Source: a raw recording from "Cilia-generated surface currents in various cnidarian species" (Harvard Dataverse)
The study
Live cnidarians of many groups (corals, anemones, corallimorpharians, zoanthids, octocorals, hydrozoans, jellyfish and others) were filmed after a concentrated suspension of fluorescent beads was applied, to trace any water movement along the body surface. There are usually three specimens or colonies per species, with no recorded treatments or controls.

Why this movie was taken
It is one recording of that survey, not chosen for what it shows. The animal is a sea anemone, a solitary polyp with tentacles around an oral disc; its orientation is unknown and no structures are labelled. Beads are 63-75 µm, seen as bright dots, clumps or clouds, and as discs when out of focus. When they were applied is not recorded. Cilia are not labelled and no tissue stain is recorded. Single-view magnified colour video under red fluorescence lighting; 300 frames, 0.1335 s apart, 1.0 to 40.9 s of a 102 s video (one frame in 4 kept, shrunk 1.50x, dark margins cropped). Scale roughly 20 µm/pixel, inferred. Beads can also move by sinking, leftover flow or the animal's own movements, and can stick in mucus; whole-view shifts and focus or brightness changes can come from the camera or operator.

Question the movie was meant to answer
Do beads move along the surface of this anemone, and if so where, in which direction and how fast?

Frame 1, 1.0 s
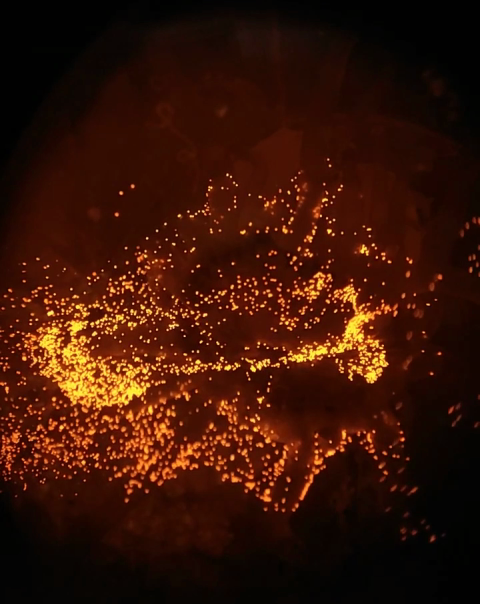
Exaiptasia is a soft, solitary polyp whose two-layered body wall forms a column, a ring of tentacles and an oral disc with a slit-like mouth. From other work, sea anemone epidermis is covered with beating cilia and a mucus film that move particles toward the mouth or off the disc and tentacles, while ciliated grooves in the pharynx drive water inward and keep the gut cavity inflated. Muscles can bend the tentacles and the disc, shifting particles without any ciliary flow. The beads, at 63-75 µm, are far larger than a cilium is long, so they report the combined pull of cilia, mucus and water, as well as sinking.

At this moment the animal carries a heavy, uneven load. Beads pack into a dense crescent on one side, connected by a narrow band to a smaller cluster opposite, around an elongated, more sparsely covered area that is probably the oral disc seen obliquely. Bead-lined projections beyond this are probably tentacles. The packing could reflect ciliary gathering, mucus trapping or simply where beads settled. Some outlying beads look stretched, perhaps because they are drifting, but one frame cannot establish transport. The test is whether beads travel relative to the tissue beneath them.

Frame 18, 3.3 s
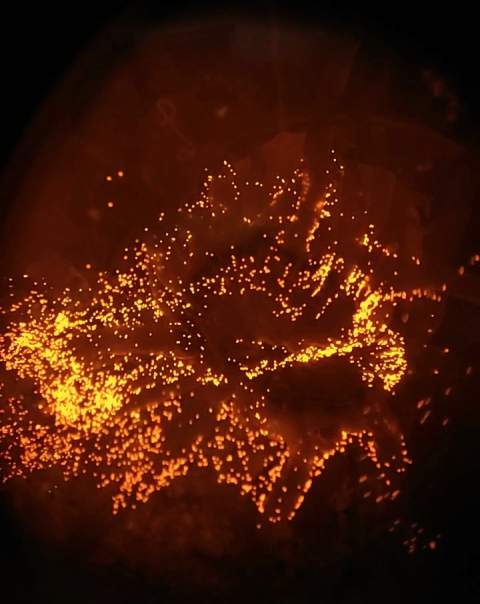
The bead load is spreading off the centre of the presumed oral disc. The dense crescent and the cluster opposite move apart. Cluster and disc beads travel at about 0.16–0.17 mm/s, while the crescent slows from about 0.20 to 0.14 mm/s as it nears the margin. The band between them breaks up on the crescent side, and beads on the far side draw into short rows pointing outward. Paths fan out in several directions from the band, which may lie along the mouth. Faint background features stay in place, so this is not a camera shift or zoom.

Outward ciliary transport would explain this. In black corals, ciliary flow typically rises toward the mouth and then runs out toward the tentacles (PMC13319206). A widening disc fits poorly: its near rim shifts by less than 0.01 mm/s, although tissue hidden under beads could not be followed. Bead-lined edges of the presumed tentacles shift outward too, at about 0.1 mm/s or less, so some tentacle movement is possible. The crescent loosens as it moves, which suggests that its beads are not one rigid mass. Three isolated outlying beads also drift outward at 0.10–0.17 mm/s, so leftover flow may contribute. Gathering toward a central mouth is not apparent here.

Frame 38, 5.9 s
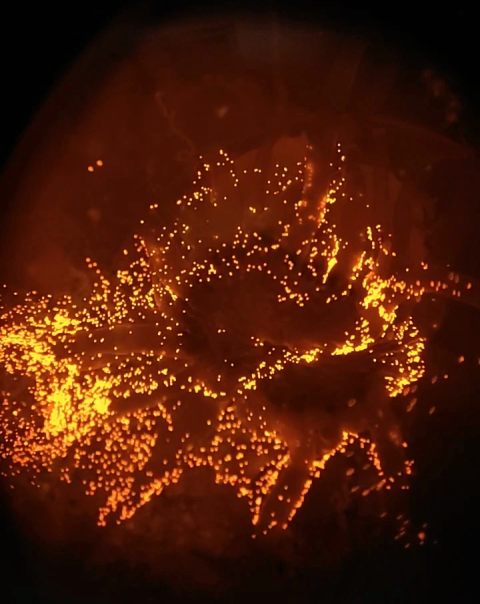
The beads keep moving outward, and the evidence for surface transport over simple widening of the disc is now stronger, because neighbouring beads part company. The cluster opposite the crescent travels outward at roughly 0.14 mm/s, while the central end of the connecting band barely advances, so the band thins and opens gaps. The dense crescent has slowed to about 0.1 mm/s as it packs against the tentacles, yet beads on the disc still run at about 0.14 mm/s, so the drive on the disc has not faded with the crescent. The near rim of the disc and the bright-edged arch of a presumed tentacle base hardly move, although beads nearer its tips shift outward, and the middle of the disc is clearing.

Near the disc margin, scattered beads draw together into a narrow string, and another row lengthens outward along a presumed tentacle. Cilia carrying beads in mucus along grooves between tentacle bases could do this, though small folds closing or tentacles lengthening could too. Two isolated beads beyond the main load also drift outward at about 0.17 mm/s, so an outward water current, ciliary or left over from bead application, remains a serious alternative.

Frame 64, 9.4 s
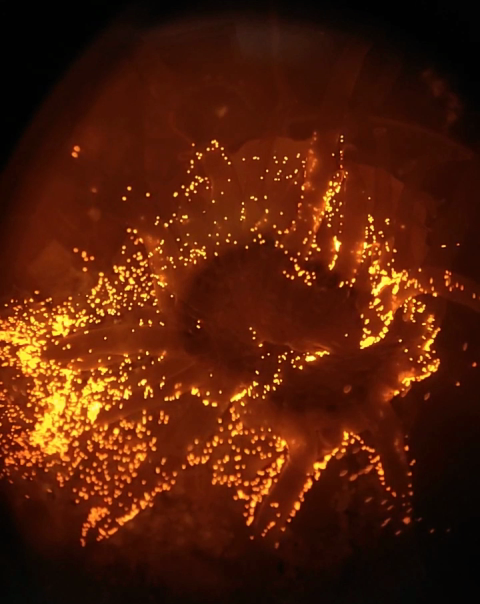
Beads continue to leave the presumed oral disc, and their motion relative to tissue is now clearer. The connecting band parts: its outer half retreats toward the margin at roughly 0.12 mm/s, gradually gathering into a compact clump, while its inner half stays near a fine ridge, probably a disc fold or mouth lip. A lone bead on nearly bare disc travels the opposite way, toward the crescent, at about 0.12 mm/s. Beads along the far rim also withdraw, so transport diverges from the centre rather than following one sweep.

The ridge and a tentacle-base arch barely shift, and the near rim moves by less than 0.01 mm/s, so disc widening cannot explain most of this. Outward ciliary transport, with mucus binding some beads, is a good candidate, although local stretching remains possible. Beads near the outer margin condense into a curved string, perhaps catching in mucus or along a tentacle edge. A distant pair beyond the main load still drifts outward at about 0.12–0.16 mm/s, so flow in the overlying water may account for part of the movement.

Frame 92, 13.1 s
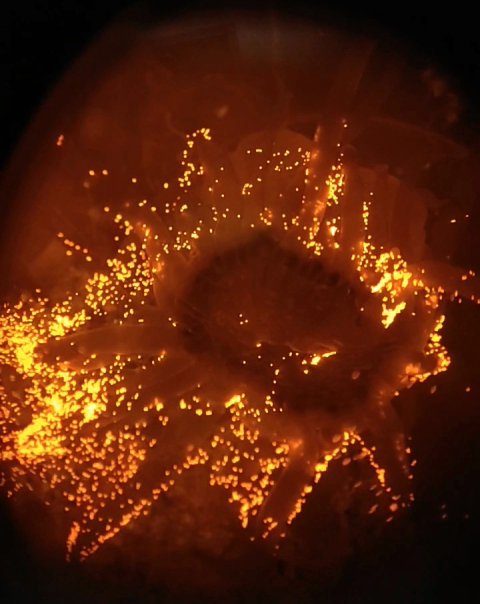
The disc keeps sending beads outward, and they now pile up at the tentacle bases. In the compact clump opposite the crescent, the inner tail travels outward at roughly 0.15–0.19 mm/s while its outer bulk moves more slowly, at about 0.1 mm/s, so the tail closes up against the base of a tentacle. Ciliary transport that slows where disc meets tentacle, helped by sticky mucus, would explain this, although shortening tissue could too.

Clearance is divergent: a small group near the mouth-like ridge crosses the bare disc toward the far rim at about 0.1 mm/s, beads at that rim withdraw between tentacle bases at about 0.13–0.2 mm/s, and others leave over the near margin. The ridge shifts far less, supporting transport across the surface. The newly exposed far rim shows short dark furrows, possibly marking internal partitions.

A bead string along a presumed tentacle edge also lengthens outward. The isolated outlying pair still drifts outward but has slowed to about 0.1 mm/s, while cleared disc beads hold about 0.14 mm/s. Motion that persists at the surface while outlying water slows favours a local drive such as cilia, without excluding leftover flow. Nothing visibly enters a mouth.

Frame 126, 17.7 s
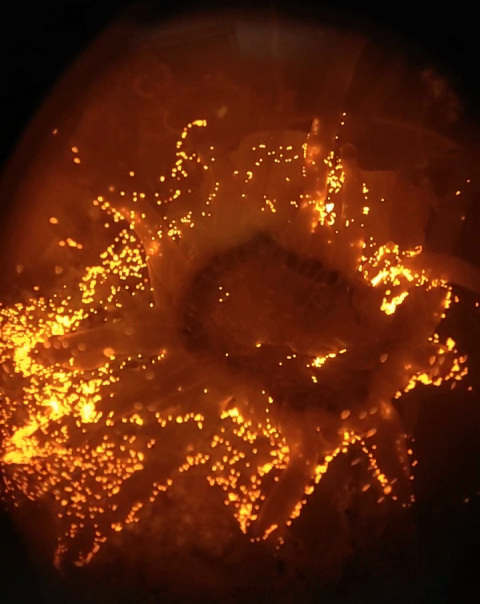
The disc is now nearly bare, and beads at two heights move in opposite directions near the crescent. From about 13–14 s large blurred discs slip from the crescent side toward the disc, while sharp beads on the same tentacle travel outward. Near 15 s one bright blurred bead passes straight over a sharp pair going the other way, so it lies at a different height, probably in the water above the tissue. It moves inward at about 0.2 mm/s. A return flow above an outward-moving surface would fit, as would a residual eddy.

On the disc, a trio near the centre heads for the tentacle bases at about 0.14 mm/s, keeping its spacing, while beads on the mouth-like ridge creep at 0.03 mm/s or less. Speed there rises with distance from the ridge, from about 0.01 mm/s on it to 0.12 mm/s or more beyond 0.4 mm. A surface flow that parts along the mouth would leave such a slow line, so mucus or a fold may help hold these beads but is not required.

At the margin, the compact clump slows to roughly 0.03–0.05 mm/s. Far-rim beads still pass outward between tentacle bases, the string beside the clump moves out and splits, and the longest near-side string breaks into pieces. An out-of-focus bead on the clump side drifts at about 0.15 mm/s, but there surface and overlying motion share a direction.

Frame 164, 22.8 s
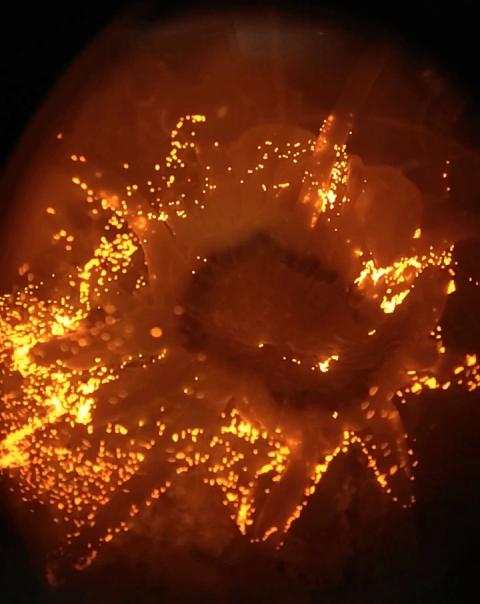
Surface clearance and the opposing overhead stream both persist. On the disc, the trio still runs outward at about 0.15 mm/s, now reaching the dark rim. Meanwhile the large out-of-focus bead travels steadily inward over the crescent side at roughly 0.2 mm/s, and fainter blurred neighbours follow more slowly, mostly at 0.11–0.21 mm/s. A recirculating flow fits: cilia sweep fluid outward along the surface while water above returns toward the disc, though residual eddies could also do this.

The mouth-like ridge keeps its main bead cluster, which creeps at only 0.02–0.03 mm/s, but beads farther from it move faster. One travels toward the compact clump and another toward the near margin, at about 0.13–0.16 mm/s. That gradient fits a surface flow that parts along the ridge, and any mucus hold is probably reversible.

At the clump, tentacles become more active. A neighbouring tentacle base rounds out while the clump's upper half is squeezed into a narrow zigzag after about 21 s, and a far-side tentacle tilts with its beads. Those movements are probably muscular or hydrostatic rather than ciliary.

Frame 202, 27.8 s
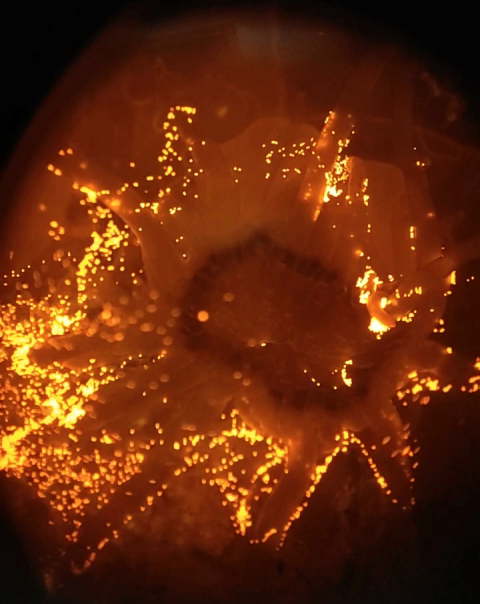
A tentacle pushes into the trapped bead clump and curls, adding muscular handling to the slower surface transport. Its smooth tip appears among the beads by 23.6 s, extends across them by 24.5 s, then bends into a hook by about 26 s and stays curled. The clump's outer arm breaks up as its beads gather around the bend. Uneven longitudinal muscle contraction would explain the curl. Contact with beads may have triggered it, but it delivers nothing to a mouth.

The cluster near the mouth-like ridge now moves off toward the margin at about 0.11 mm/s and stretches into an arc, while one bead exactly on the ridge stays behind. Its creep has sped up several-fold, and nearby beads now move faster than beads at a similar distance did before. This could mean a sticky hold gave way, but drift from a slow dividing line into faster surface flow would also accelerate it. The trio continues outward past the dark rim more slowly, at about 0.1 mm/s.

Above them, the large blurred bead and several neighbours move inward over the disc at about 0.1–0.2 mm/s. Their persistence keeps a return flow above outward surface transport plausible, though residual eddies are not excluded.

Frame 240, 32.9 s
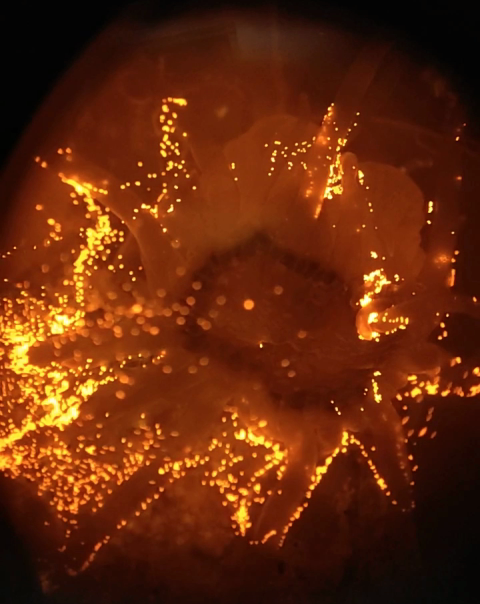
The anemone's surface keeps clearing. The cluster from the mouth-like ridge crosses the rim toward a gap between tentacle bases at about 0.13 mm/s, straightening from an arc into a short row. Smaller beads beside it take a slightly different outward path at about 0.15 mm/s. One bead stays on the ridge, where surface motion is slowest, so either mucus or a still point in the flow could keep it there.

The blurred beads change my reading of the overlying water. Several move in parallel, mostly at 0.12–0.2 mm/s, and the leading ones, at about 0.2 mm/s, have now passed the middle of the disc without visibly slowing or turning. That looks more like a cross-current above the animal than the inward return flow I favoured. It could be residual flow or one arm of a larger eddy; their height is inferred from blur and from passing over sharp beads.

The tentacle in the clump tightens its hook by about 30 s, then holds it, with beads lying in its crook and in two outward rows. Sustained muscle contraction probably maintains this curl. A broad smooth lobe nearby also bulges outward, perhaps by hydrostatic filling.

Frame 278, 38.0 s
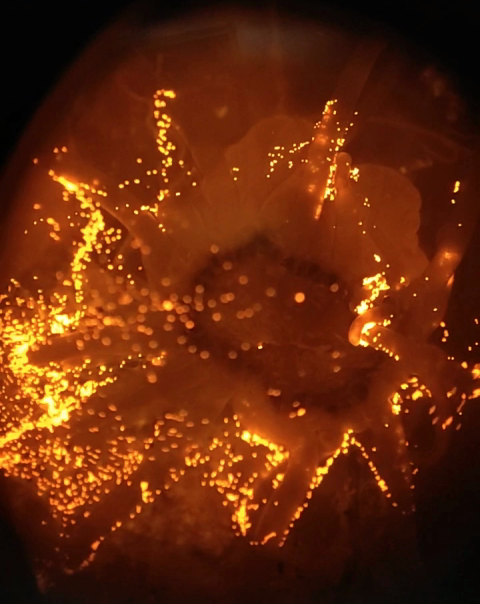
The water above the disc now carries more blurred beads from the crescent side toward the clump. They stay nearly parallel at about 0.12–0.2 mm/s, and the leaders, at about 0.2 mm/s, approach the opposite rim without clearly slowing or turning. Similar motion over the near margin makes this a broad stream, which strengthens the cross-current reading. It may be residual flow or part of an eddy; cilia need not drive it.

Near the surface, clearance becomes collection at the tentacles. The row from the mouth-like ridge continues outward at about 0.1 mm/s and meets beads at a tentacle base, while smaller companions travel at about 0.10–0.16 mm/s toward a neighbouring tentacle's string. One ridge bead stays fixed despite the stream overhead, held by mucus or simply lying where the surface flow divides.

Where the row arrives, a bead string draws into an arc around a rounded lobe and separates from its outer part between about 36 and 37 s. That fast rearrangement suggests a tentacle bending or shortening by muscle, as does the hooked tentacle, whose bead row swings outward around its bend.

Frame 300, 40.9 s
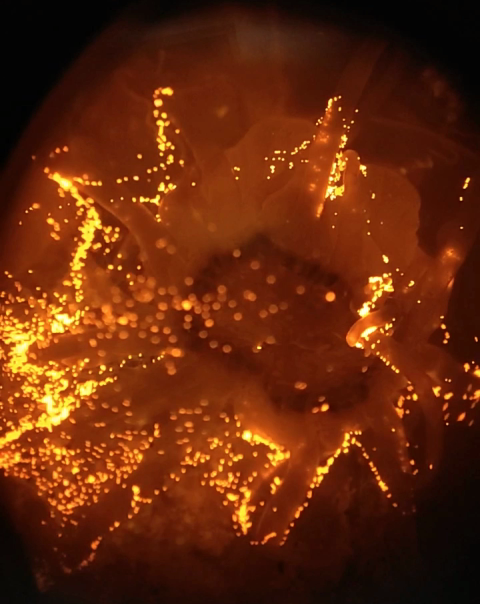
The anemone ends this interval with a nearly bare disc and beads held at its tentacles, while the blurred stream keeps crossing overhead. The leading bright bead moves about 0.2 mm/s toward the hooked tentacle, but beads behind it travel at only about 0.15 mm/s. The stream is therefore not uniform: flow varies with position or height, perhaps slowed near tissue. No bead clearly turns back, so recirculation remains unproven, and cilia need not drive this layer. One blurred bead drifts up to the ridge bead without dislodging it, consistent with different depths.

Bead strings along several near-side tentacles also stay fixed, so capture there outlasts transport. Around the rounded lobe, the bead arc narrows into a short column, mostly after 39.8 s. Beads at its outer end disappear one after another, while others come into view on the lobe's far side from about 40 s. The lobe is probably swelling or bending across its bead load, more like muscular or hydrostatic reshaping than ciliary carriage. The hook stays curled, though its outer bead row shifts outward. No bead visibly enters a mouth, so the sequence favours clearance over feeding, with ciliary drive inferred.

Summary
From other work, anthozoan cilia drive water along the tissue surface and, in black corals, out from the mouth toward the tentacles (PMC13319206), while muscles and gut pressure reshape disc and tentacles. Here the presumed oral disc shed its bead load outward in directions that fan out from a mouth-like line. From 1.0 to about 9 s the crescent and opposite cluster separated and their connecting band parted, with little disc widening at the near rim, where it could be measured. By 17.7 s the disc was nearly bare, with beads collected among the tentacles. A trio crossed it at about 0.15 mm/s while beads near the mouth-like ridge only crept. Most of that cluster sped up after about 23 s and reached the tentacle bases by 38 s; one bead remained. Many tentacle strings persisted, probably held by mucus. A tentacle pushed into the trapped clump at about 23.6 s and stayed hooked, and a lobe reshaped another bead string around 40 s, both probably muscular or hydrostatic. From about 13–14 s blurred beads, above the tissue, moved in from the crescent side and later crossed the disc. Nothing visibly entered a mouth.

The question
Largely answered for motion, not for cause. Beads move along the surface, outward from the mouth-like line to the margin and between tentacle bases, mostly at 0.1–0.2 mm/s by the inferred scale. Disc beads fell only from about 0.18 to 0.14 mm/s between 1 and 17 s, while the crescent fell from 0.20 to 0.02 mm/s as it packed at the margin. Near-rim tissue moved by less than 0.01 mm/s, so disc widening explains little. Two other recordings of this species, one in a nearly identical posture and possibly the same animal, also show beads fanning outward from near the mouth. The blurred stream, at 0.1–0.2 mm/s, is probably overlying water. Sustained, diverging motion favours cilia, but they are not visible; sinking down a sloping disc and leftover flow could contribute.

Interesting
1. Water layers move differently. On the crescent side a blurred bead passed over sharp beads going the opposite way near 15 s. The other recording in similar posture also develops a late stream in the same direction. This could renew water at the disc. The opposition is clear; a ciliary cause or closed loop is not, since no bead was followed around. Side-view tracking in settled water, with cilia reversibly stopped, would test it.

2. The mouth-like ridge is a slow line. Beads on it barely moved, and speed rose to 0.12 mm/s or more beyond 0.4 mm. Beads there might linger long enough to be sampled as food. The gradient is measured; whether the surface flow simply divides there or mucus also holds beads is open, as the cluster moved faster after 23 s than beads at a similar distance before. Mucus staining, and inert beads compared with food-coated ones, would test it.

3. A tentacle curled into the trapped clump and kept its hook from about 26 s to the end. Contact might trigger handling or cleaning, but this is one event and could be spontaneous. Comparing curling after bead contact, bead-free touch and no touch would test it.

